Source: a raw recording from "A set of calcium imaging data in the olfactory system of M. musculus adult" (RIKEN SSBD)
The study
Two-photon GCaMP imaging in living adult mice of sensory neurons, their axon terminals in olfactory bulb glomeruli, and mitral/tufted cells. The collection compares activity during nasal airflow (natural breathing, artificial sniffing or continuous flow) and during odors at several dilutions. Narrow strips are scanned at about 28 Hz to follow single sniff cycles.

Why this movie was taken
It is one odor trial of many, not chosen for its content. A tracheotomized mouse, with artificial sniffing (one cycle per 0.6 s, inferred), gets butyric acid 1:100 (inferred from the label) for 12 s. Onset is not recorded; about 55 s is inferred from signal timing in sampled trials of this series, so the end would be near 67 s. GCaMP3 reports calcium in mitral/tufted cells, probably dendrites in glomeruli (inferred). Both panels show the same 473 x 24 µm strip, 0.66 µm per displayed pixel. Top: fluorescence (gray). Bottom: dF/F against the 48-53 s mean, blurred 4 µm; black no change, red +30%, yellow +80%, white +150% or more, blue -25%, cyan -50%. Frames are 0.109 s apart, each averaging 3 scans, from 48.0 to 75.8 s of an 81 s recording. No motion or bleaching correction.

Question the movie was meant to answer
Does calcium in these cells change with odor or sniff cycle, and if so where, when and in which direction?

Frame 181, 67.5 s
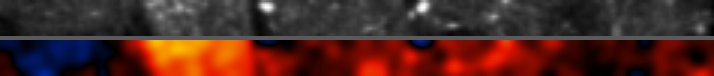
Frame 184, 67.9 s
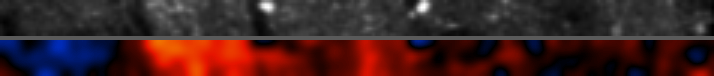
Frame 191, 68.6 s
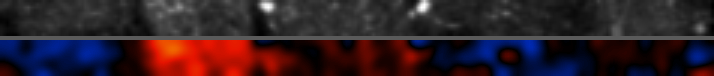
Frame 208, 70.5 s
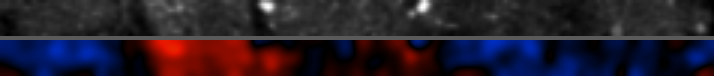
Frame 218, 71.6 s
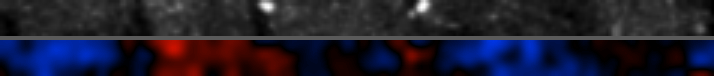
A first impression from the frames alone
Odor-evoked activity outlasts the odor in one sharply bounded domain and stays on the sniff clock. Most domains clear with a time constant near 0.5 s, but the holdout decays over several seconds. Its pulses at 68.2, 69.4, 70.0, 71.1, 72.4, 73.1 and 74.3 s fall within about 0.1 s of multiples of the earlier 0.6 s rhythm, with some beats missing. Timing by each sniff suggests input still carried or gated by airflow rather than slow indicator decay or free-running reverberation. The notes report this in four trials. Which step holds the memory (odor in mucus, receptor, sensory neuron or bulb) is unknown.

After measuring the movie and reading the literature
One patch keeps pulsing after the smell ends
In four of four repeats in one field of view, one patch of the mouse smell centre stayed active for several seconds after a butyric acid smell apparently ended, and this fading activity still pulsed in time with the pumped sniffs.

What cannot be tested comes first. These movies have no blank trials, pump stops, odor sensor or sensory axons, so they cannot say where the memory sits. All four trials share one field, odor and dilution, and presumably one animal; odor end and pump cycle are inferred.

Mitral and tufted cells gather input in glomeruli, each fed by one receptor type, so neighbouring domains can keep different time. Here most domains respond to butyric acid and clear soon after the odor apparently ends near 67 s. One does not. In 4 of 4 trials it decays with a time constant of 2.3-3.3 s, against 0.3-0.5 s in the left domain and D and 0.9-1.6 s in the mid domain. Left and D fall below their starting level meanwhile, so global drift is not the cause. Its right edge is sharp; its left edge is graded.

The tail pulses with the pump. In 4 of 4 trials the pump frequency is stronger than every other tested frequency, and 33 peaks cluster on a blank-air clock. In the first seconds alone the margin is tiny in trials 11 and 12, although the four trials agree in phase beyond a shifted null. Steep falls inside the tail match decay elsewhere, so a slow indicator is unlikely. Averaging three scans still samples each sniff 5.5 times and could not create this.

So 'still patterned by airflow' is supported. 'Input rather than reverberation' is not shown, because plain air drives small pulses here before odor and would modulate a depolarized cell too. Timing gives a hint. Pulses lag blank-air timing by 61-115 ms during odor and by -1 to 22 ms afterwards, nearer to the earlier -10 to -24 ms. That holds in 4 of 4 trials on two clocks and 3 of 4 on a third; trial 13 is slow to return, and domain E returns too. Relative to brightness, pulses are larger than before odor in 4 of 4 trials, but barely in trial 13, and later in only 2 of 4. Residual odor remains a serious rival: pulse-to-elevation ratio does not shrink after odor. Against it, this domain does not start earlier, and lag does not keep growing.

The source paper was not readable. The nearest opened paper, PMC6597857, reports mitral/tufted responses outlasting sensory input within one artificial inhalation; fly glomeruli show long post-odor calcium; a vertebrate afterimage is known to me here only by title. What remains is a repeatable local example, mechanism untested.

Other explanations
1. Residual odor in tubing, nose or mucus, re-delivered by each sniff to a sensitive receptor (about 0.35). For: pulse-to-elevation ratio is no smaller after odor (0.15-0.17) than during it (0.10); a higher threshold elsewhere could explain early clearing. Against: lag grew as the odor response shrank (51 to 111 ms) then fell to 27 ms by 67.3-69.2 s; the holdout does not start earlier (10% rise 55.3-55.5 s throughout; 50% often 0.1-0.3 s later). Altered inhibition or waveform could also shift phase.
2. Bulb reverberation or depolarization modulated by air: not excluded, part of the best explanation. Reverberation with no airflow influence: below 0.05, contradicted by 4 of 4 locked trials.
3. Slow indicator, buffering or saturation: about 0.05; neighbours with the same GCaMP3 clear in 0.3-0.5 s and the tail has fast falls.
4. Motion, focus or tissue pulsation as sole cause: below 0.05; dark gaps show at most 0.04 against 0.11. A small part of the pulse may be brightness-proportional motion.
5. Light from neighbours: left is below baseline and unlocked when the holdout pulses most.

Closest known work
Nearest opened: PMC6597857, mouse, artificial inhalation: mitral/tufted responses can outlast sensory input, source unclear. Differs: one inhalation, not seconds after a 12 s odor. Left as new: the seconds-long, pump-locked tail in one domain beside early-clearing neighbours.
PMC5960692 (opened): in flies, calcium in sensory axons and projection neurons outlasts 10 s odors by glomerulus; cites Patterson 2013 for vertebrates. Differs: insect, no sniff.
Patterson, Lagier and Carleton 2013 PNAS, PMC3761593 (not openable): by title, bulb odor representations 'persist as an odor afterimage'; possibly the closest of all, details unchecked.
PMC7378796 (opened): air rhythm alone locks sensory and bulb neurons; not post-odor.
PMC7073388 (opened): compares decay and respiration-locked fluctuation in homologous glomeruli; no long tail reported in the passages read.
PMC3610170 (opened): glomerular mitral/tufted calcium predicted from sniffs; offset responses from sniff bursts.
PMC3432043 (opened): excitability and input shape respiratory rhythm in mitral/tufted cells.
PMC4684409 (abstract only): accessory-bulb mitral cells fire persistently through slow sodium removal.

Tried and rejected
Repeated frames: none, smallest successive difference 4.5 gray levels. Clipping: about 0.05% of pixels. Averaging 3 scans gives 0.109 s frames, 5.5 per sniff: enough for a 0.6 s rhythm, and it cannot make a seconds-long tail in one domain only. Lossy 8-bit display, gamma and no offset subtraction affect amplitudes, not pulse times; the dF/F color panel was not used for measurement. The excerpt stops at 75.8 s, before full decay, so tau is approximate. Registration jumps in three trials inflate shift spread; motion was judged from dark gaps. A frequency fitted to the odor epoch gave drifting phase, so blank-air clocks from left, D and E were compared. Holdout minus D lag, ms, needs no clock: before -46, -58, -37, -65; odor 71, 63, 18, 32; after -32, -37, -14, -21. Row-wise left-edge widths failed in some trials (0 or negative) and were dropped. Late bumps in E (trials 11, 13) do not repeat. My first draft called the pulses enlarged; a check weakens that.

